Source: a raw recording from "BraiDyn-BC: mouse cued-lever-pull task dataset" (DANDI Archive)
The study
The collection links cortex-wide calcium imaging to behaviour in 25 mice learning, over 15 sessions, to pull a lever with the right forelimb within 1 s of a tone and hold it for water.

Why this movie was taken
It is one unselected excerpt from training day 2 (52 of 88 trials rewarded) and may be uneventful. The awake, head-fixed male (VGluT1-Cre::Ai162, 177 days) expresses GCaMP6s in excitatory neurons; the signal is population activity, not single cells. Dorsal cortex is seen through intact skull: olfactory bulbs top, visual cortex bottom, left hemisphere left. Left panel: blue-excited fluorescence, fixed contrast. Right panel: blue minus violet dF/F, against each pixel's 25th percentile in the clip, -5.2% (black) to +25.3% (white); some blood-flow signal remains on vessels. 199 frames, 0 to 59.4 s, 0.3 s apart, each averaging 9 raw frames, so faster changes are blurred. No spatial scale. Tones (0.2 s): 7.9, 18.3, 31.1, 50.0 s (successful pull); 3.8, 45.3 s (too short); 13.6 s (missed). Water: 8.4, 18.6, 31.4, 50.4 s. Sensors also logged pulls and licks outside trials, e.g. pulls at 22.7-23.4, 26.9-27.2, 36.1-36.7, 40.2-41.3 s.

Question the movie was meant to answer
How, if at all, does activity across dorsal cortex vary with tones, pulls, licking, water and body movement, where and when?

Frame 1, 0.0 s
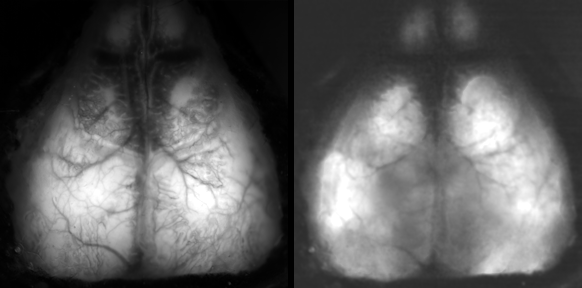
The system is the dorsal cortex of an awake mouse learning to answer a tone with a right-forelimb pull. When excitatory neurons fire, calcium enters them and GCaMP6s brightens; through intact skull, each point pools many cell bodies and much neuropil. The raw fluorescence mixes this activity with indicator expression, bone clarity and absorption by surface vessels, so the dF/F map is the better guide. Auditory cortex lies at or beyond the lateral edge, so tone responses may be hard to see. Forelimb commands should engage frontal and motor cortex, more strongly on the left if the crossed corticospinal pathway dominates, while licking, whisking and posture typically recruit wide areas of both hemispheres.

The cortex is already active, nearly 4 s before the first tone. Frontal-motor cortex is high on both sides, as is lateral cortex around the face and whisker somatosensory areas, most strongly on the left, and posterior, probably visual, cortex is raised too, more on the right. Medial parietal and retrosplenial cortex stay comparatively low, so excitation is regional rather than uniform. The sensors logged no pull or lick here, and body movement over the first 2 s averaged only about a third of the session mean, so this looks spontaneous unless a movement just before the clip, or whisking that no sensor records, drove it. GCaMP6s decays slowly, so some signal may be left over from earlier firing.

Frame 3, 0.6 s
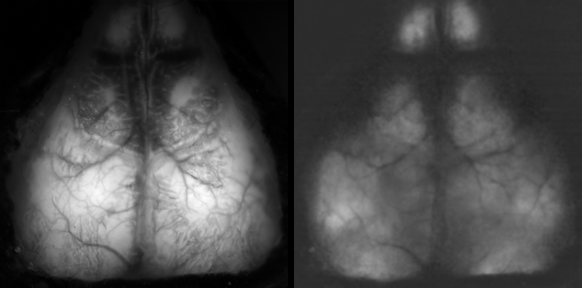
The bout of cortical activity is ending while the olfactory bulbs become more active. Between 0.0 and 0.6 s, dF/F falls steadily across frontal-motor and lateral somatosensory cortex on both sides. A decline this quick fits population firing having dropped sharply by the start of the clip, leaving calcium to be pumped out and GCaMP6s to unbind it. Left lateral cortex and the posterior visual margins keep some signal, while medial parietal and retrosplenial cortex, low at the start, change least.

The bulbs do the opposite: both brighten by 0.3 s and stay high at 0.6 s, so this is not a shared brightness drift. Mitral and tufted cells are the bulb's VGluT1 output neurons, so they are the likely source; a burst of sniffing or an odour could drive them, though breathing is not shown and residual blood-flow signal may contribute. No tone or water has come yet, so both changes look spontaneous.

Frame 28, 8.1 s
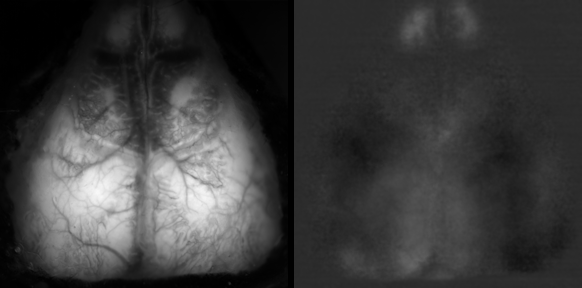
The cortex falls quiet, engages widely as the mouse answers the first tone with licking and a short pull, then settles again. By 1.8 s the opening bout has decayed, leaving a small left posterior patch. At 4.2 s, 0.4 s after the tone, frontal-motor and somatosensory cortex are up on both sides with no clear left bias, while posterior visual cortex stays low. Licking was logged from 4.0 s but the lever only at 4.6 s, so this first rise goes with licking, arousal or the tone rather than the completed pull. The sagittal sinus and a posterior vein are brightest; they contain no neurons, so this is probably a blood-volume change that may also inflate the cortical signal.

Activity then moves backward while body movement is about three times the session average. Limb-trunk and parietal cortex lead at 4.8-5.4 s, and by 6.0 s posterior visual cortex peaks near 19% on both sides; at 6.9 s frontal cortex is below baseline while visual cortex remains raised. The bulbs are only modestly active at 3.0 s and peak near 11% at 6.0 s with the posterior cortex, perhaps as sniffing follows the movement.

At 8.1 s, just after the second tone, only faint medial parietal-retrosplenial signal appears; any response to the successful trial is not yet clear.

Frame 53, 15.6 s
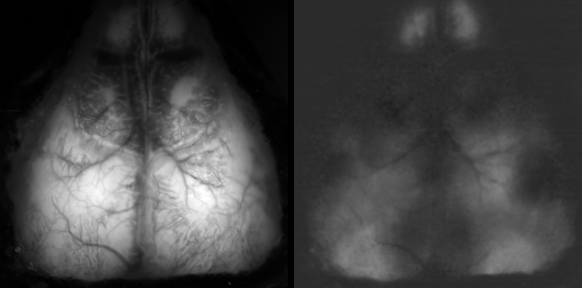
The rewarded trial raises both hemispheres as pulling and licking begin, both logged at 8.2 s, and a second wave follows when they stop. The sinus and cortex start to brighten by 8.4 s, frontal-motor cortex peaks near 12% at 8.7 s, and by 9.3 s limb-trunk/anterior parietal cortex is strongest while retrosplenial and visual cortex are low. Pulling, licking and reward overlap here, and the near-symmetry argues against a purely right-forelimb command. The signal ebbs by 10.2 s as licking ends, then somatosensory, parietal and especially visual cortex rise again to about 11.1 s, with the bulbs peaking at 11.4 s, while body movement is more than twice average. At 12.0 s frontal cortex is low and both visual areas still high; by 13.2 s these fall below baseline and the bulbs go quiet.

The missed tone at 13.6 s is also followed by broad activation at 14.1-14.4 s. No pull was logged, but the mouse licked at 13.9-14.3 s, so neither a pull nor reward is required and licking is a likely driver. Right frontal cortex responds about as strongly as in the rewarded trial, while left sensorimotor cortex is weaker than at 9.3 s, perhaps reflecting the missing forelimb action. By 15.6 s frontal cortex is quiet, while visual and right parietal-somatosensory cortex and the bulbs are raised. Frontal-then-visual ordering has now followed three tones, probably a state shift after movement.

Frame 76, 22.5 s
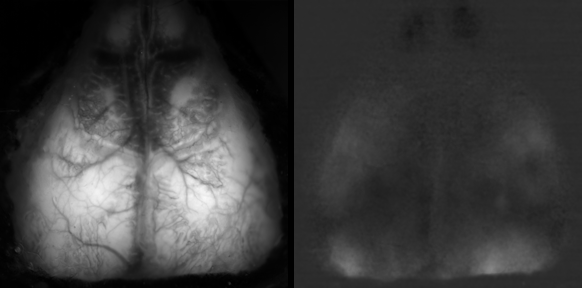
The second rewarded trial again engages both hemispheres, but cortex also activates without a tone when the mouse licks. From 15.9 s, with licks logged at 15.9-16.2 s and body movement above twice average, the sinus brightens and frontal-motor cortex rises, more on the right; by 16.8 s excitation runs from frontal-motor to visual cortex and is strongest in limb-trunk/anterior parietal cortex. No pull was logged, so licking and the accompanying body movement are the likely drivers. By 18.0 s, just before the tone, frontal and lateral cortex are below baseline and only left visual cortex stays clearly high.

At 19.2 s, 0.6 s after water and during continuous pulling and licking, frontal-motor, somatosensory and visual cortex are strongly active while retrosplenial cortex stays low. Frontal signal is stronger on the right, near 14% against 10%, so a left-dominant forelimb command is again not evident. The sagittal sinus brightens as at 4.2 s, warning of a blood-flow contribution.

Activity fades by 20.1 s, as the mouse stops pulling and licking, and is gone at 21.3 s. Visual margins rise again by 22.5 s, with the bulbs below baseline. Since visual cortex was already high at 19.2 s, frontal-then-visual ordering is looser than I suggested.

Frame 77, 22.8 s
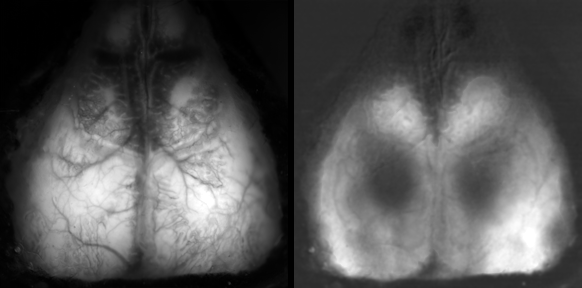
A sudden, cortex-wide burst of excitation begins without a tone, as the mouse makes the self-initiated pull logged from 22.7 s. Within 0.3 s, frontal-motor cortex on both sides, the lateral margins and posterior visual cortex rise together, so neither cue nor water is needed for broad recruitment. Posterior-lateral cortex on the right responds most and frontal activation is nearly symmetric, so again no left-forelimb-area dominance appears; arousal, posture or whisking accompanying the pull probably contributes.

An oval territory in each hemisphere, probably limb-trunk somatosensory and adjoining parietal cortex, stays close to baseline. The recruitment is therefore selective, perhaps because these areas are less driven or locally inhibited at movement onset. The medial strip, including retrosplenial cortex, rises more than in the rewarded trials, though vessel and movement residue may add to it. The bulbs remain below baseline. The visual margins were already raised at 22.5 s, so their activity may have begun before the pull.

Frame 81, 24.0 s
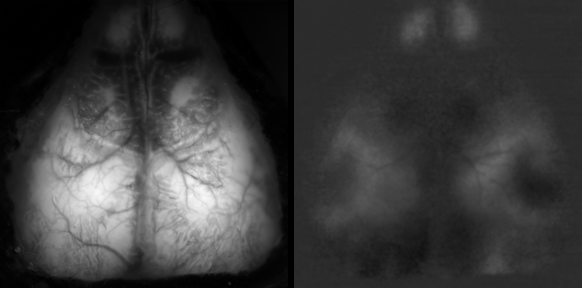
The cortex-wide burst fades at different speeds during the pull: visual cortex gives way at once, frontal cortex by release. At 23.1 s posterior visual cortex has halved, whereas frontal-motor cortex keeps about 85% of its signal; by 23.4 s, as the pull ends, frontal signal has also halved, and it is near baseline at 24.0 s. The visual fall is quick for GCaMP6s, but comparing the two panels, the violet-excited reference hardly moved there at the peak, so that peak was mostly calcium rather than blood flow. The sagittal sinus does brighten briefly, as it has with other licking and pulling.

The limb-trunk and parietal territories that were near baseline at 22.8 s now join in modestly, peaking at 23.4 s, so their recruitment is late rather than absent. Parietal-somatosensory cortex outlasts frontal cortex through 23.7 s, perhaps carrying touch and proprioceptive feedback. The stronger right-sided signal, however, does not fit feedback from the right forelimb alone, so whole-body movement is plausible.

By 24.0 s medial frontal, retrosplenial and much of visual cortex, plus a right lateral patch, are below baseline. Visual cortex does not outlast frontal this time, further weakening that ordering. Both olfactory bulbs instead climb from 23.1 s, following the limb-trunk rise, perhaps with renewed sniffing.

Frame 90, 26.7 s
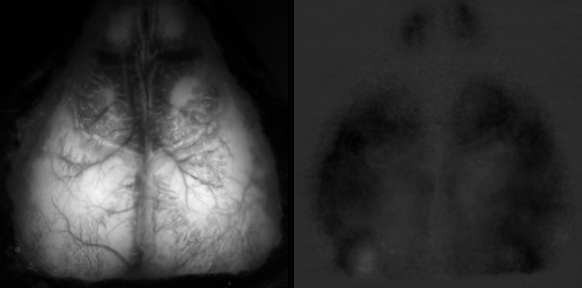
The cortex drops into a post-movement trough after the pull ends at 23.4 s, and no build-up is visible before the next one. By 24.6 s frontal-motor, lateral somatosensory and much of posterior visual cortex are below baseline on both sides. Paired parietal/limb-trunk territories, which joined the burst late, shrink to small cores by 24.9 s and are below baseline by 25.2 s. Their prolonged signal could be lingering somatosensory firing or slow GCaMP6s decay. The trough probably reflects mainly reduced excitatory firing: it persists at 25.2 s when the violet-excited reference is back near baseline, and body movement in these 2 s is only a tenth of the session mean. The deep right lateral dip largely recovers by 25.8 s.

The bulbs fall from high at 24.0 s to below baseline by 25.8 s, shortly after limb-trunk cortex does. Small posterior, probably visual, patches appear on the right at 25.8 s and on the left at 26.4 s, suggesting local spontaneous activity.

At 26.7 s, just before the pull logged at 26.9 s, frontal and lateral cortex are low again, so any preparation is too small, local or brief to show here.

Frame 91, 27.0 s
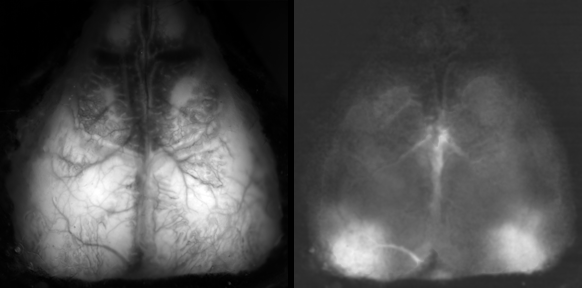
The second self-initiated pull, logged from 26.9 s together with licking, coincides with an abrupt activation led by visual cortex rather than frontal-motor cortex. In one 0.3 s step, posterior, probably visual, territories on both sides go from near or below baseline to the strongest cortical signal on the map, 17-21%. Frontal-motor cortex rises only modestly and almost symmetrically, to about 5%, again with no left forelimb dominance, while somatosensory and parietal cortex climb weakly out of the trough. Similar pulls can therefore accompany different cortical patterns: at 22.8 s frontal and lateral cortex took a larger share.

Arousal, eye movement or a change in visual input could drive both visual cortices, but none is shown. The small left patch at 26.7 s may be an early sign.

The sagittal sinus, its tributary veins and a left posterior vein brighten sharply too. The tissue hardly shifts sideways, so this is probably a venous pressure or volume change as the mouse moves and licks, and it could also inflate the weak, diffuse rise; the focal visual signal is less easily explained that way. The bulbs return only to about baseline.

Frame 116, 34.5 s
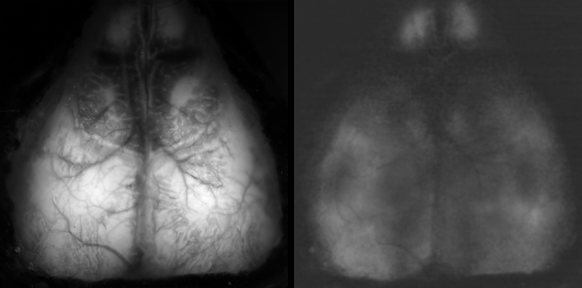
The third rewarded trial recruits frontal cortex first and limb-trunk cortex later. With pulling and licking from 31.2-31.3 s, frontal-motor and lateral somatosensory cortex peak at 31.8 s and remain strong at 32.1 s, higher on the right frontally, near 18% against 13%, so left dominance is again absent. Limb-trunk/parietal cortex peaks about a second after frontal, at 32.7 s, and is the strongest region at 33.3 s, as the mouse stops; visual cortex is low and the pattern has dissolved by 34.5 s. Since pulling and licking lasted throughout, the late phase could be somatosensory feedback from limbs and posture.

Before the tone, the visual burst at 27.0 s is followed by a frontal peak at 27.3 s, then diffuse activation at 27.9-28.2 s. Visual cortex stays active on the right to 28.8 s. At 29.4 s, with no lick or pull logged, frontal cortex jumps, especially on the right, while limb-trunk territories fall below baseline. The blood-sensitive violet reference there is nearly unchanged, so this dip is probably reduced firing. Frontal activity is therefore not specific to cue, reward or lever; orofacial movement that missed the sensors is possible. A weaker rise at 30.6 s, strongest in right visual cortex, also precedes the tone.

The bulbs are high at 28.2 and 34.5 s and low around the tone, each rise following the cortical activation.

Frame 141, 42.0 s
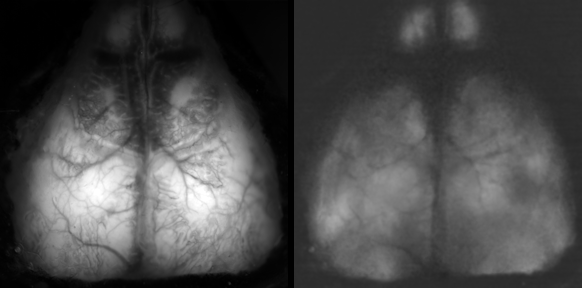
Two more uncued pulls, each with licking, again recruit both hemispheres from a low cortical state. At 35.7 s, 0.4 s before the first, the paired limb-trunk/parietal territories are well below baseline while a right lateral, probably somatosensory, patch is fading. Frontal-motor cortex rises from 36.3 s, and by 36.9 s, just after release, excitation spans frontal-motor to parietal cortex, but retrosplenial cortex stays low.

At 38.4 s a faint retrosplenial pair is raised in an otherwise quiet cortex, perhaps reflecting disengaged rest. At 39.6 s, 0.6 s before the second pull, the limb-trunk territories and left visual cortex are deeply depressed. The violet-excited reference is raised, not lowered, in limb-trunk cortex at both dips, so arriving blood does not explain them; the blue signal alone dips too, though less, which points to reduced firing. In mice making self-initiated pulls, other work found motor cortex inhibited seconds beforehand and limb cortex especially informative about the coming pull [PMC9671502], but two dips here do not establish preparation.

At 40.8 s, mid-pull, frontal-motor and limb-trunk cortex are both strong, without left dominance; the bright sinus warns of a blood-flow contribution. The diffuse activity lasts through the pull and outlasts it at 42.0 s, as the bulbs rise.

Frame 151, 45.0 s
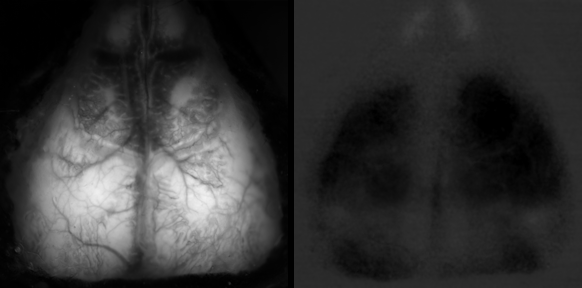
The cortex runs through a full cycle of excitation and depression around a single uncued lick, logged at 43.9 s, with no tone, pull or reward. The earlier diffuse activity drains from frontal cortex first: by 42.6 s visual and parietal cortex outlast it, and by 42.9 s frontal-lateral cortex is below baseline. At 43.5 s the pattern inverts, and by 43.8 s frontal-motor cortex reaches about 12% on both sides with lateral somatosensory cortex, while visual cortex stays below baseline and limb-trunk/parietal cortex lags. This resembles 29.4 s, so it may be a recurring state. Here it begins just before the lick and the sinus brightens with it, so an orofacial command or the movement leading to tongue contact is a plausible source.

Excitation spreads into parietal cortex by 44.1 s and is strongest in visual cortex, equally on both sides, at 44.4 s. Frontal-then-visual ordering therefore recurs here without a tone. By 45.0 s frontal, somatosensory and much of visual cortex are below baseline, so the tone at 45.3 s will arrive in a low state with no visible anticipatory rise. The bulbs fall to near baseline by 43.5 s and recover only weakly.

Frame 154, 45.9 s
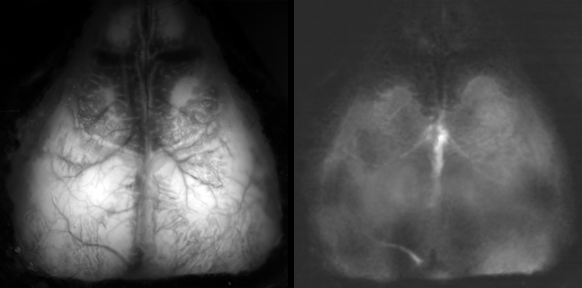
The second too-short trial lifts the cortex from its trough into broad, bilateral excitation as licking begins, before the pull is logged. At 45.3 s, around tone onset, frontal and lateral cortex are still depressed and the posterior visual areas have sunk further. Licks are logged from 45.5 s; by 45.6 s most of the cortex has climbed above baseline, and by 45.9 s frontal-motor and somatosensory cortex are clearly raised, somewhat more on the right. The pull comes only at 46.1 s, so this rise fits licking, arousal or the tone better than lever movement itself. An oval in left sensorimotor cortex lags its surroundings, so the hemisphere opposite the pulling limb shows no lead before the pull. Parietal cortex joins, but medial posterior cortex stays lower.

The sagittal sinus, its tributaries and a left posterior vein stand out at 45.6 s, before the cortical rise is strong. As at 4.2 and 27.0 s, this comes with the start of licking and suggests a venous blood-volume change as the mouse acts, rather than sideways brain motion, which is minimal. The bulbs remain near baseline, as they have at the onset of other bouts.

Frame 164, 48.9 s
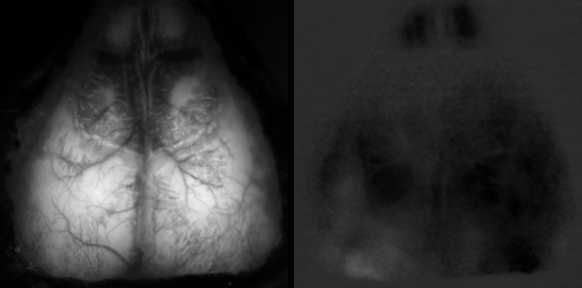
The too-short trial runs through the full sequence: broad excitation, a late limb-trunk phase, then depression. By 46.5 s, 0.4 s after the logged pull, the limb-trunk and anterior parietal territories are the most active on both sides, the lagging left sensorimotor oval has largely caught up, and retrosplenial and medial visual cortex stay low. The sinus and veins have lost their brightness while limb-trunk cortex strengthens, and body movement is about twice average, so this phase is probably mostly neuronal, perhaps somatosensory feedback from the pull and posture.

Frontal signal has largely faded by 47.4 s, when the posterior visual margins are strongest, so frontal-then-visual ordering returns. By 48.0-48.3 s paired troughs sit in the limb-trunk territories, deeper on the left, while a right lateral patch lingers. The violet-excited reference is not lowered there, so delayed blood absorption is an unlikely cause; reduced firing fits better as the body goes still.

The bulbs peak around 47.1 s, half a second or so after limb-trunk cortex, and are far below baseline by 48.9 s. Only left posterior visual cortex is then clearly raised, and most other areas are low before the 50.0 s tone.

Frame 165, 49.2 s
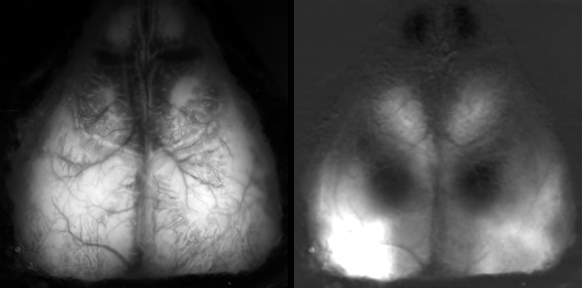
The cortex fires its most intense local burst of the clip so far, 0.8 s before the tone, with no pull or lick logged and body movement at only a fifth of the session average. Within 0.3 s, left posterior-lateral, probably visual, cortex exceeds the top of the dF/F scale, growing from the small patch already raised at 48.9 s. Its right counterpart rises clearly but much less, so a strongly lateralised drive, such as an eye movement or right-field input, is possible; spontaneous synchrony is another explanation, including the brief, large discharges reported in some other GCaMP6 mouse lines [PMC5604087], which this movie cannot test.

Medial frontal-motor cortex switches on almost symmetrically, and lateral cortex rises too. The paired limb-trunk territories climb only to about baseline, remaining islands of low activity as at 22.8 and 43.5 s; in a still animal, little limb or trunk input may reach them. The sinus and left posterior vein stay darker than the surrounding cortex, unlike at 27.0 s, and the violet-excited reference changes little in frontal and right visual cortex, so this burst is probably mainly neuronal. The bulbs remain depressed. Because the cue has not sounded, this is not a tone response, and a single event cannot establish anticipation.

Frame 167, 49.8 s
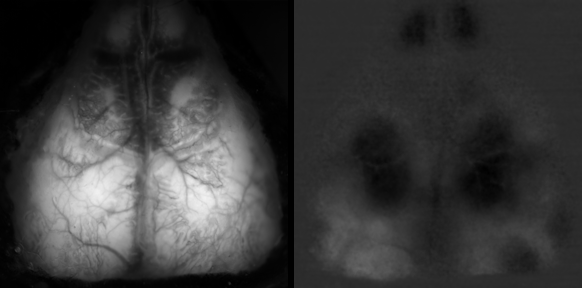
The pre-tone burst collapses within 0.6 s, so the cortex will meet the 50.0 s tone in a low state, with no visible build-up in frontal or forelimb cortex. Left visual cortex falls from beyond the top of the dF/F scale to moderate signal by 49.5 s and only a weak residue at 49.8 s, while frontal-motor signal falls by about a third and then vanishes on both sides. Halving in about 0.4 s is fast for GCaMP6s; in this mouse under anaesthesia comparable events took half a second or more. Firing must have stopped abruptly, with incompletely corrected blood absorption perhaps hastening the fall, but the small violet-excited changes at the peak give little reason to think blood flow enlarged it.

The limb-trunk territories sink well below baseline, and the depression spreads forward, probably into forelimb sensorimotor cortex, on both sides. The violet reference is raised here, opposite to absorption by arriving blood, and its subtraction deepens the dip: the blue signal alone is only slightly low. Modestly reduced firing is therefore likely. A small right visual patch also dips, while the bulbs stay depressed.

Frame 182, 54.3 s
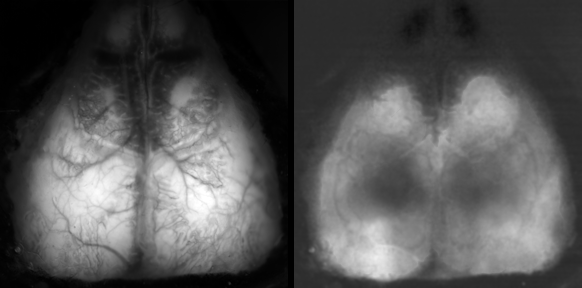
The fourth rewarded trial takes the cortex from venous and frontal signal to a long limb-trunk phase, and another pull then triggers a sharper burst. At 50.4 s, as water arrives with licking and pulling just begun, the sagittal sinus and veins outshine modest bilateral frontal-motor activity, suggesting a venous volume change during movement. By 51.3 s frontal, lateral somatosensory and limb-trunk/parietal cortex are raised on both sides without left dominance. The limb-trunk territories are the strongest at 52.2 s and fade by 53.4 s; licking lasted to 52.3 s and the pull to 53.0 s, consistent with feedback from limbs and posture. Visual cortex sinks well below baseline by 52.8 s.

At 54.0 s left visual cortex is already rising, and at 54.3 s frontal-motor, lateral and visual cortex surge together during an uncued pull logged at 54.2-54.4 s, with a lick at 54.4 s. The burst is strongest in left visual cortex, while limb-trunk cortex rises least and the bulbs are depressed. The map resembles both the 22.8 s pull burst and the 49.2 s burst that came without any logged action, so the same cortical state can occur with or without a pull; the pull may be one expression of it rather than its cause.

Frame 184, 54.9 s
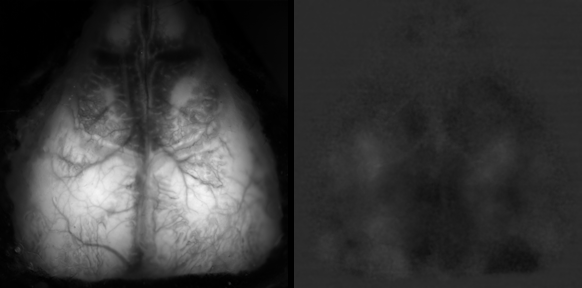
The pull-linked burst shuts down within 0.6 s, as the 49.2 s burst did, just after the lever is released at 54.4 s. By 54.6 s frontal-motor and left visual cortex have lost more than half their signal and lateral cortex nearly half, on both sides, and by 54.9 s they are near or below baseline. Synchronised firing has probably stopped. The fall is faster than GCaMP6s decay readily explains, so blood absorption may hasten it, but the violet-excited reference had moved by only about a tenth of the burst in these areas, so blood flow did not make the peak.

Limb-trunk cortex shows no late phase this time, unlike after the 22.8 s pull and the rewarded trials, which fits a short pull with little body movement. Only faint paired patches remain, anterolateral to it in probable somatosensory cortex. Medial parietal and retrosplenial cortex sink below baseline, and a right visual patch dips most, as it did at 49.8 s. Reduced firing or delayed blood absorption could cause these dips. The bulbs meanwhile recover to nearly baseline as the cortex falls.

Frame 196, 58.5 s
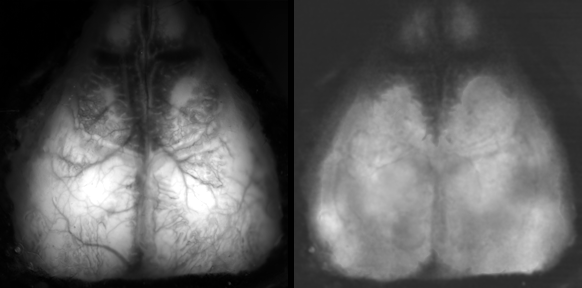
The cortex swings from its widest depression to its most nearly uniform excitation of the clip, as the mouse makes uncued pulls at 57.4-57.6 and 58.0-58.3 s and licks from 57.5 to 58.1 s. At 55.5 s frontal-motor and lateral cortex sit at or near the bottom of the dF/F scale on both sides, while the midline is relatively spared. The violet-excited reference is almost unchanged in frontal and lateral cortex, so quieter firing is the likelier cause there; in visual cortex it is lowered too, so blood absorption may deepen that dip.

Recovery starts medially: a retrosplenial pair appears by 56.1 s, a left posterior visual patch at 56.7 s, then a bilateral medial frontal-to-retrosplenial strip at 57.3 s, just before the first pull, perhaps a coordinated midline network. By 57.9 s most of the cortex is active; the bright sinus and left posterior vein again accompany the start of pulling and licking. These vessels fade by 58.5 s as excitation strengthens, now including retrosplenial and limb-trunk cortex, strongest in left posterior-lateral cortex. Body movement rises to about twice average, and the bulbs, depressed at 56.1-56.7 s, now rise too, perhaps with sniffing.

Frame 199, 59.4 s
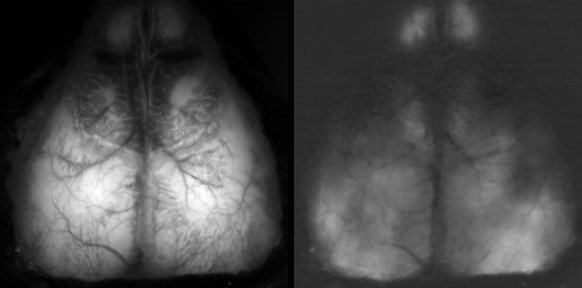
The excitation drains from front to back after the last pull ends at 58.3 s, so the clip ends with the frontal-then-visual order. At 58.8 s frontal-motor cortex is already weakening, first laterally on the left, while limb-trunk cortex holds and posterior visual cortex peaks on both sides, the right now matching the left. By 59.4 s frontal and lateral somatosensory cortex are near baseline, leaving visual cortex, weak limb-trunk signal and a small medial frontal patch, clearest on the left. The later visual peak cannot be leftover indicator signal alone, so firing probably shifted backward, as body movement continued at about twice average after pulling and licking stopped. The sinus and left posterior vein stay darker than cortex, making venous brightening an unlikely source.

The bulbs brighten by 58.8 s and stay high as the cortex falls, trailing limb-trunk cortex as after earlier bouts, perhaps with sniffing.

Across the clip, every logged licking bout comes with frontal excitation on both sides, with or without a tone, pull or water. A few strong bursts had no logged action, notably at 29.4 and 49.2 s. Licking and whole-body movement therefore explain more of the activity than tone, reward or a right-forelimb command, but internally generated bursts must be added.

